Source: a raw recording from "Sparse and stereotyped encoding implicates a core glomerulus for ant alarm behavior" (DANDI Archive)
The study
The authors image odour-evoked calcium signals in the antennal lobe, the brain's first smell centre, of living clonal raider ants (Ooceraea biroi). They ask how alarm pheromones are represented across glomeruli and how alike this is between individuals.

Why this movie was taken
It is one of many recordings across ants given alarm pheromones, general odorants or paraffin oil (negative control); nobody chose it for what it shows. The worker, 97-104 days into adulthood (ie1-DsRed, ObirOrco-QF2, 15xQUAS-GCaMP6s), has GCaMP6s in olfactory sensory neuron axons, brighter as calcium rises. The alarm pheromone 4-methyl-3-heptanol (48%) is given from 2.3 to 7.3 s. Right antennal lobe, two-photon; up is lateral, right is anterior, though the picture may be rotated or mirrored. Left: fluorescence, dim planes brightened. Right: rise over the first two volumes, black 0% or less to white +226%; falls are not shown. Maximum projection of 8 of 33 planes (35-140 µm deep), so depth is lost. 40 frames, about 1.2 s apart, 0-47.18 s; 0.385 µm per pixel. Sideways movement was corrected, bleaching was not; movement or depth drift can cause speckle, patches or bright edges at right.

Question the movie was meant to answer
Does fluorescence in the antennal lobe change around the odour pulse and, if so, where, when and for how long?

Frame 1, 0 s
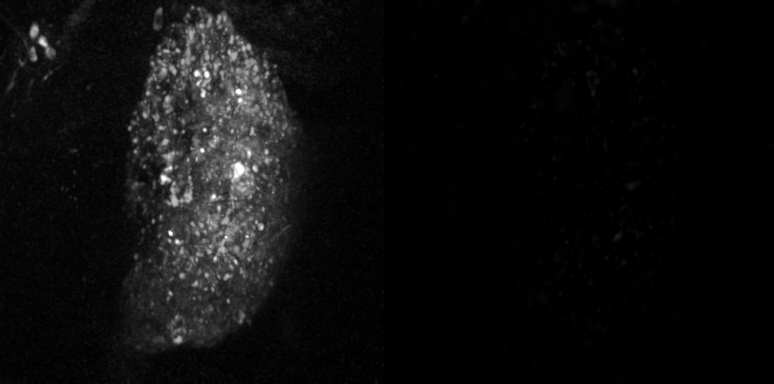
The olfactory sensory neurons of this worker send axons from the antenna into the antennal lobe, where they end in glomeruli, small knots of synapses with projection neurons and local interneurons. In insects generally, neurons expressing the same odorant receptor converge on the same glomerulus, so an odour's identity appears as a pattern of active glomeruli; clonal raider ants have about 500. Orco, the co-receptor needed by odorant receptors, drives GCaMP6s here, so the signal reports calcium in the sensory input rather than in the lobe's output neurons. When odour opens the receptor channels, spikes travel to the axon terminals, calcium enters and GCaMP6s brightens. The pulse of 4-methyl-3-heptanol will test whether an alarm signal recruits few glomeruli or many.

The lobe is now at rest, 2.3 s before odour. Labelled axons fill an oval neuropil with densely packed puncta, some much brighter, probably from more GCaMP6s or higher resting calcium; one snapshot cannot separate these. A few cell-like bodies with thin processes also fluoresce outside the lobe; their identity is unclear. The change map is almost empty, as expected because this volume helps set the baseline; its faint specks are probably noise or slight movement. It therefore does not show that the axons are silent.

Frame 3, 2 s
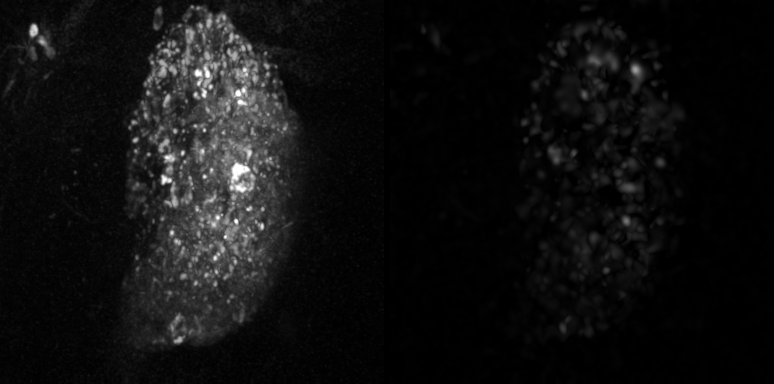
The lobe changes abruptly just as the pulse begins, but most of the change is probably the brain moving. After two nearly unchanged volumes, this one, at about 2.4 s and so just after valve opening, shows weak rises scattered across the lobe, with a few stronger, rounder patches toward its lateral end. Early calcium entry into odour-activated axon terminals could produce such patches within a second, but only if odour reached the antenna almost at once.

The raw volume also shows that many puncta have changed outline: the large bright central spot has broadened and shifted medially, and a spot near the medial end now resolves into a ring. Some of the cell-like bodies outside the lobe have also faded while one stands out. Together these suggest that the tissue shifted in depth. The ant may have moved, perhaps as the airflow was switched; nothing here shows that odour caused it. The speckle is therefore not evidence of broad activation. The lateral patches are the better candidates for odour-responsive glomeruli, if they strengthen in place during the pulse.

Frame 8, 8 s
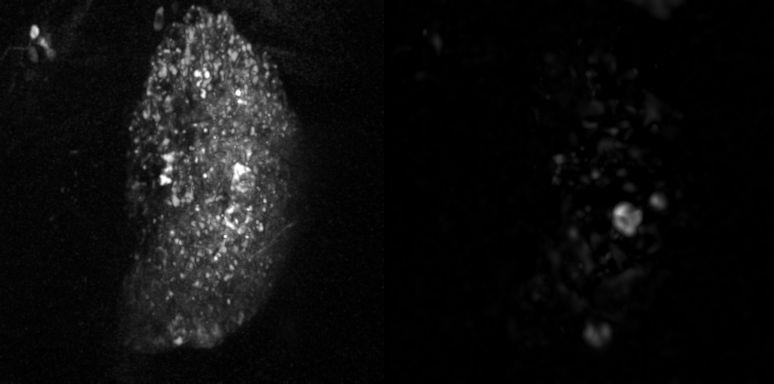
A few glomeruli now switch on: calcium has probably entered the terminals of receptor neurons tuned to this pheromone. Most of the lobe keeps the same weak speckle until about 7.3 s, but in that volume the flanks of a glomerulus at the medial end already brighten, with a matching new arc of puncta in the raw volume, and a small patch stirs beside the middle of the lobe. By about 8.5 s one large round patch stands out in mid-lobe, up by about 95%, with the smaller one beside it and the medial one now compact. The largest matches a new ring of bright puncta medial to the bright central spot, as expected if axon terminals fill a glomerulus's outer shell.

The first rises therefore come about five seconds after the valve opened and around its closing, far too long for receptor transduction or GCaMP6s alone. In a later study of these ants the switch to the odour vial had a 3 s delay (PMC11265976), so slow delivery probably explains much of the lag. That makes an off-response unlikely, though the volumes are too slow to exclude it.

The lateral patches I favoured never strengthened and have now faded with the speckle, so they were probably movement. That fading suggests the tissue shifted back, but a shift alone poorly explains such compact, glomerulus-shaped rises.

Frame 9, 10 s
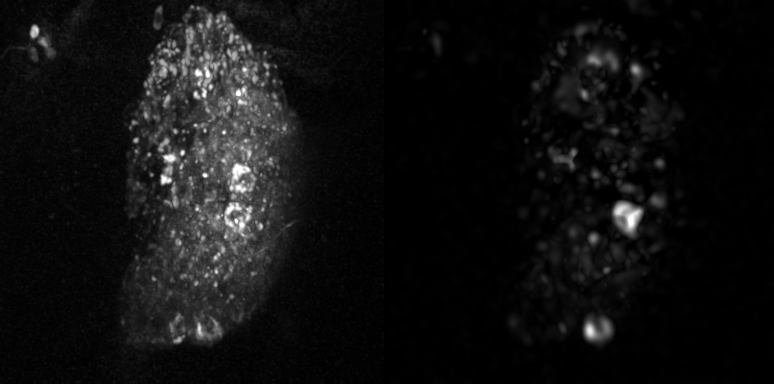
The terminals in two glomeruli are probably still taking in calcium more than two seconds after the valve closed, so the response remains sparse and late. The mid-lobe patch, about 11 µm across and so about the size expected of one glomerulus, has brightened strongly in place from about 95% to 160%, and the one at the medial end has grown into a crisp ring matched by a bright ring in the raw volume. Odour still reaching or lingering at the antenna after valve closure would sustain receptor neuron firing; an off-response is less likely because the rises began around closure.

The small patch beside the mid-lobe glomerulus stays nearly as bright as before, at about 60%, and looks dim only because its neighbour has grown. It is therefore a possible weaker responder. The bright central spot now looks ring-like too, yet shows little rise: high fluorescence alone does not mark a responding glomerulus.

Weak speckle has returned across the lobe, with irregular arcs laterally. Along with reshaped puncta, this suggests another tissue shift, which may also exaggerate the two main rises. The lateral patches need to persist before they count as responses.

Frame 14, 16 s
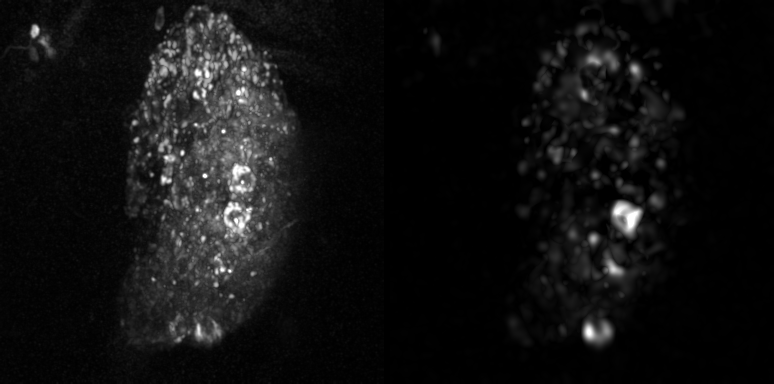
The terminals in the two main glomeruli probably still hold raised calcium about eight seconds after the valve closed, as both patches stay bright in place with no clear decline. GCaMP6s usually fades within a few seconds once calcium falls, so the indicator alone is unlikely to sustain this plateau. Odour lingering at the antenna or prolonged receptor neuron firing could do so, but a lasting shift in depth could also hold part of the rise up.

A third site joins late. Between these two glomeruli, a small crescent appears by 11 s, peaks around 12-13 s and then dims slightly, alongside a newly bright cluster of puncta in the raw volume. It may be part of a more slowly recruited glomerulus, or terminals carried into a sampled plane.

The lateral patches persist too, but so does the speckle across the lobe. Persistence was therefore too weak a test: tissue that stays displaced would pass it.

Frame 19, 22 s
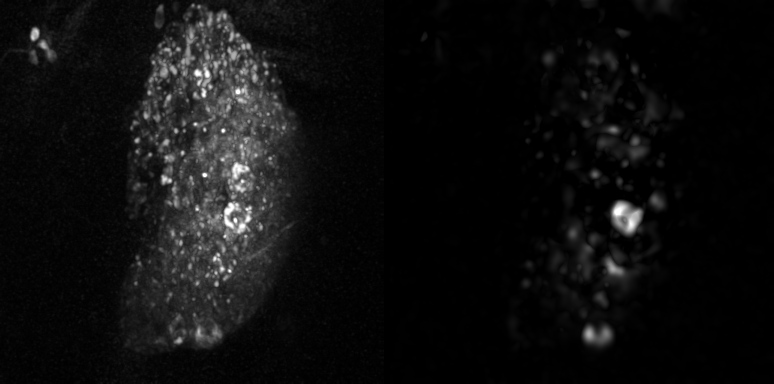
The terminals in the two main glomeruli probably keep calcium raised more than 14 seconds after the valve closed, and this interval gives the best evidence so far that their response is not just movement. Through 21 s both stay bright with little decline, while the crescent halves for one volume at 17 s and recovers, so its brightness depends strongly on depth. Then, within a single volume, the lateral arcs and much of the speckle collapse together while puncta change shape and the bodies outside the lobe change appearance. So many sites falling at once fits tissue moving back toward its earlier depth better than axons shutting off in unison.

The lateral arcs were therefore probably displacement, settling the doubt about them. The mid-lobe glomerulus survives the shift as a compact ring at about 150%, and the medial one persists more dimly; that dimming could be calcium starting to fall or simply a different depth. The crescent loses little, which modestly favours a real late response. The small patch beside the mid-lobe glomerulus had been fading but brightens again as the arcs vanish, the opposite of the displaced sites, so it too is probably a weak, lasting responder. Lingering odour or prolonged receptor neuron firing remain the likeliest causes of the plateau.

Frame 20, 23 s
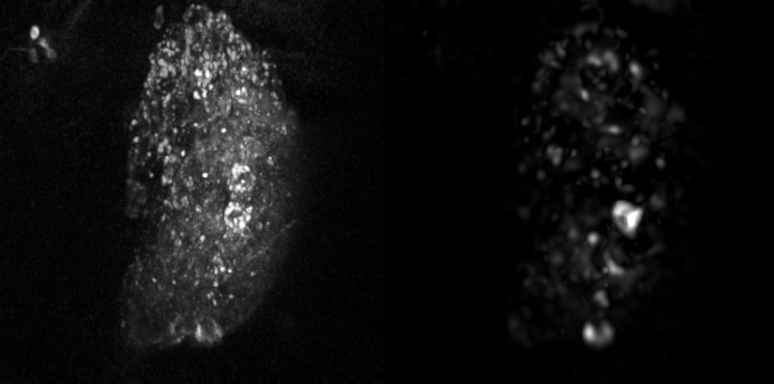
The receptor neuron terminals in the mid-lobe glomerulus probably still hold high calcium nearly 16 seconds after the valve closed. Their patch stays intense in place, although its outline changes from a ring to a wedge, as expected if the imaging planes now cut the same glomerulus at another level.

The rest of the lobe points to another depth shift. Within one volume, weak rises reappear at many lateral and edge sites, while puncta in the raw volume change shape and the bright central spot again looks like a ring. Widespread new axon firing this long after the pulse is less likely.

The medial glomerulus brightens, more on one side, alongside a sharper rim in the raw volume, but regains only about half of what it lost at 22 s. Its dimming was therefore probably part depth and part calcium beginning to fall. The crescent is unchanged at about 110%, consistent with a lasting response. A bright spot beside it returns with the shift; it had been visible before 22 s and vanished with the lateral arcs, so it behaves like displaced tissue rather than a new site.

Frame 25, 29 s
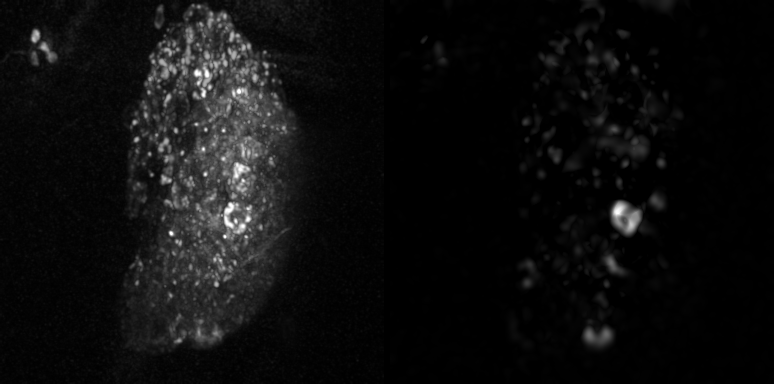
The receptor neuron terminals in the mid-lobe glomerulus probably still hold raised calcium almost 22 seconds after the valve closed, although it has begun to fall slowly. From 23 to 28 s the lobe holds one stable pattern, and within it the mid-lobe patch slips from about 160% to 135% and the medial one from about 95% to 75%, while the lateral arcs do not fall. With the tissue apparently steady, this is a fairer sign of decline than the jumps between depths, but uncorrected bleaching could contribute.

By 29 s the lateral arcs and most of the speckle collapse within one volume, as at 22 s. The bright central spot loses its ring shape and the bodies outside the lobe look different, so the tissue has probably shifted depth again. The mid-lobe patch becomes a ring once more; the medial one dims but stays, and the small patch beside the mid-lobe glomerulus brightens, as it did in the earlier excursion. The spot beside the crescent vanishes, so it was probably displacement, whereas the crescent remains faintly. A response in these few glomeruli outlasting repeated shifts fits lingering odour or prolonged firing, which this recording cannot separate.

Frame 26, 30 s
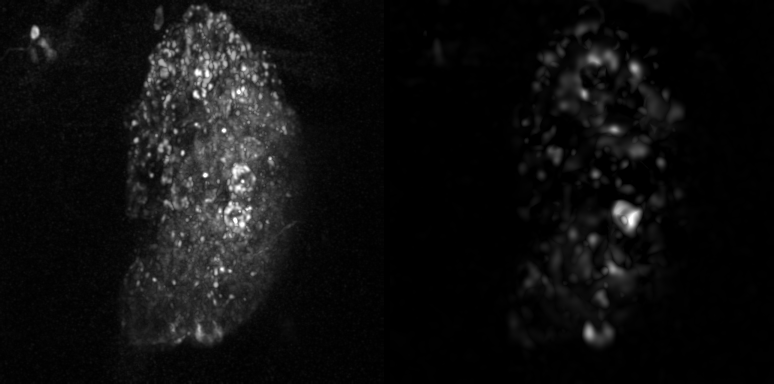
The receptor neuron terminals in the mid-lobe glomerulus probably still hold raised calcium about 23 seconds after the valve closed, while the tissue around them seems to have shifted depth again. Within one volume, rises reappear at many lateral sites and across the medial half. The bright central spot turns ring-like and the bodies outside the lobe change shape. So many simultaneous changes fit displacement better than new axon firing.

The mid-lobe patch switches from a ring back to the wedge seen after the shift at 23 s, so the lobe has probably returned to a similar depth. The brief volumes near 22 and 29 s look like short excursions from one displaced position, perhaps caused by body or muscle movement. The medial glomerulus brightens again, more on one side, which makes depth a likelier cause of its dips than falling calcium. The spot near the crescent also returns, supporting its reading as displacement.

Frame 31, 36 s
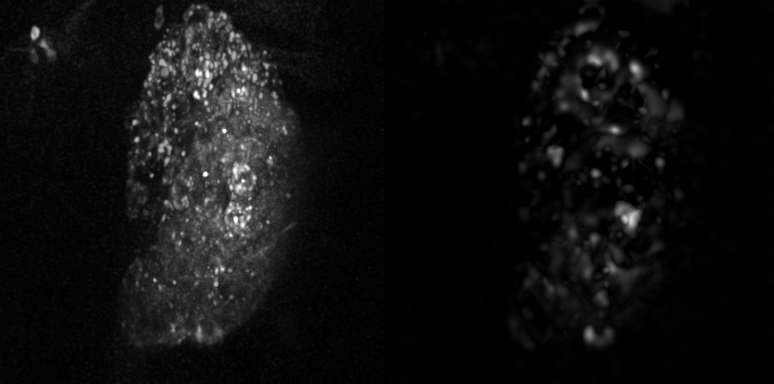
Calcium in the terminals of the mid-lobe glomerulus is probably still falling, slowly, yet remains raised about 29 seconds after the valve closed. Its patch keeps the same wedge shape and position while dimming from about 135% to 110%, most clearly after 34 s. The lobe otherwise holds nearly one displaced pattern, with only a brief flicker near 35 s, so this is not another abrupt depth jump.

The lateral arcs now act as a rough internal control. They end as bright as they began while the mid-lobe patch fades, so bleaching alone is an unlikely cause; this strengthens the hint of decline at 29 s. The arcs themselves track depth, so a small local drift could still contribute.

The medial glomerulus loses about a third of its rise, proportionally more than the mid-lobe one, and its rim weakens in the raw volume. Two responding sites fading together while displaced tissue stays steady fits odour clearing slowly from the antenna, or receptor neuron firing winding down. The crescent is weaker too.

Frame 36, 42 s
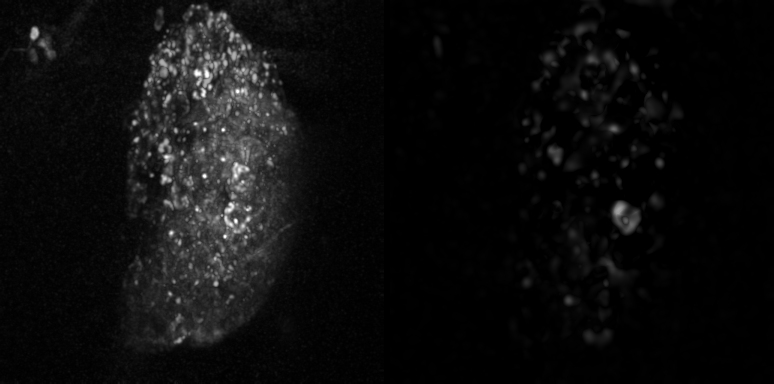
The receptor neuron terminals in the mid-lobe glomerulus probably still hold raised calcium about 35 seconds after the valve closed, and the slow decline continues. From 36 to 41 s their patch slips from about 110% to 90%, mostly on its brighter side, and the medial glomerulus and crescent weaken too. The lateral arcs flicker up and down with small movements but finish about where they started, so this loss again looks more like falling calcium than bleaching or drift, although neither is excluded.

By 42 s the lateral arcs and much of the medial haze fade together within one volume, as at 22 and 29 s, so the tissue has probably shifted back in depth. The mid-lobe patch again becomes a compact ring, matched by a ring of bright puncta in the raw volume. Its survival across a third such shift supports a real, very prolonged response, with lingering odour or continued firing still the likeliest causes.

The medial glomerulus dims sharply at the shift, so depth is the main suspect for that sudden drop. The crescent remains faint.

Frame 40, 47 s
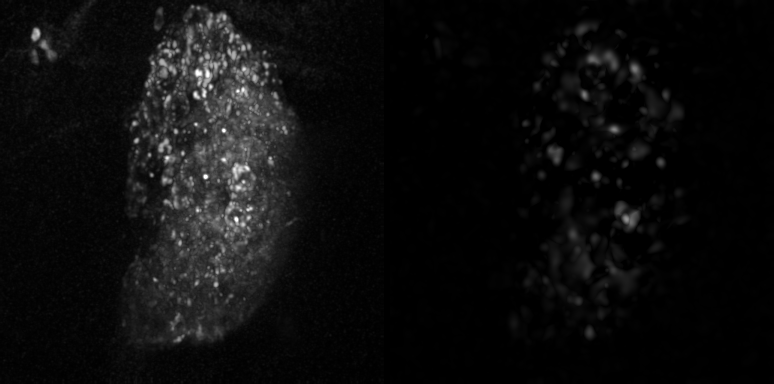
Calcium in the terminals of the mid-lobe glomerulus is probably near the end of its long fall, yet still looks raised, by roughly 55%, when the recording ends about 40 seconds after the valve closed. At 44 s the lateral arcs and medial haze return within one volume, so the tissue has probably shifted depth again. From then on the mid-lobe patch fades a little further, but the lateral arcs lose about a third of their brightness over the same seconds, and only some scattered spots hold steady. Its ring of puncta also loses definition in the raw volume. This last step may therefore be depth drift as much as calcium; the firmer evidence of decline is the slow loss since about 21 s, which the lateral arcs did not share through 41 s.

The medial glomerulus is reduced to a small spot and the crescent merges into haze; neither can now be called active or silent. Overall, the recording best supports a sparse, delayed and very prolonged response, convincing mainly in the mid-lobe glomerulus. Without an odour measurement at the antenna, lingering pheromone and persistent firing remain indistinguishable.

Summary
Each glomerulus collects axon terminals from olfactory neurons, in insects generally those sharing a receptor. GCaMP6s therefore reports their calcium, the sensory input to the lobe. Before odour the map is nearly empty (0 s). At about 2.4 s scattered rises appear as puncta change shape, probably because the tissue shifted in depth. At 7.3 s, around valve closure, a glomerulus at the medial end begins to brighten; by 8.5 s a mid-lobe glomerulus and a small patch beside it stand out too. The two main sites are intense by 10 s, and a crescent between them joins at 11-13 s.

The mid-lobe rise peaks near 180% at about 13-15 s and survives sudden depth shifts near 22, 29 and 42 s; the medial one dips with them. From about 21 s both fade slowly, to about 135% and 70% at 30 s and 55% and 15% at 47 s. Lateral arcs did not fall through 41 s, so most of this is probably falling calcium; uncorrected bleaching is too small to explain it, as the lobe's overall brightness drops only about 15%. After 44 s the arcs fade as well, so the last step is uncertain.

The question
The movie answers this partly. Fluorescence changes after the pulse begins, most convincingly in one mid-lobe glomerulus and fairly convincingly in one at the medial end. Both are clear by 8.5 s and last more than 30 s; exact offsets are unclear. The same two sites, and the small side patch, also rise in another 48% trial and a 3% trial in this ant, at similar delays. The crescent is less certain, because no clear crescent appears in those trials. The widespread lateral rises track depth shifts and probably are not odour responses. Sparse responses fit other work on this species (PMC11265976). Without a paraffin-oil comparison the pheromone is not proven to be the cause, and falls in calcium were not displayed.

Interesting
1. Calcium rises about five to six seconds after valve opening and long outlasts the pulse. Slow delivery is likely: a later study of these ants reports a 3 s delay in its olfactometer (PMC11265976). At 3% the onset came about one volume later and the rise faded sooner, as lingering odour would predict, although dose-dependent firing could do the same. I am confident of the lag, less of the cause of persistence. A photoionisation detector at the antenna, with antennal recordings and varied pulse lengths, would separate these.

2. The mid-lobe rise often forms a ring, suggesting that receptor terminals mainly occupy the glomerulus's shell. I am moderately sure, since depth shifts alter its outline. Single-plane stacks with synaptic and projection neuron labels would test this.

3. The small patch beside the mid-lobe glomerulus and the spot beside the crescent behave in opposite ways. The patch holds about 60% to 16 s and brightens again when the tissue moves back near 22 and 29 s, so it is probably a weak third responder. The spot is present from 6 s, vanishes with each large shift back, and in the 3% trial appears at 2.4 s, before any compact rise, so it is probably displaced tissue. Volume-wise depth registration using a calcium-independent marker and oil controls would decide.

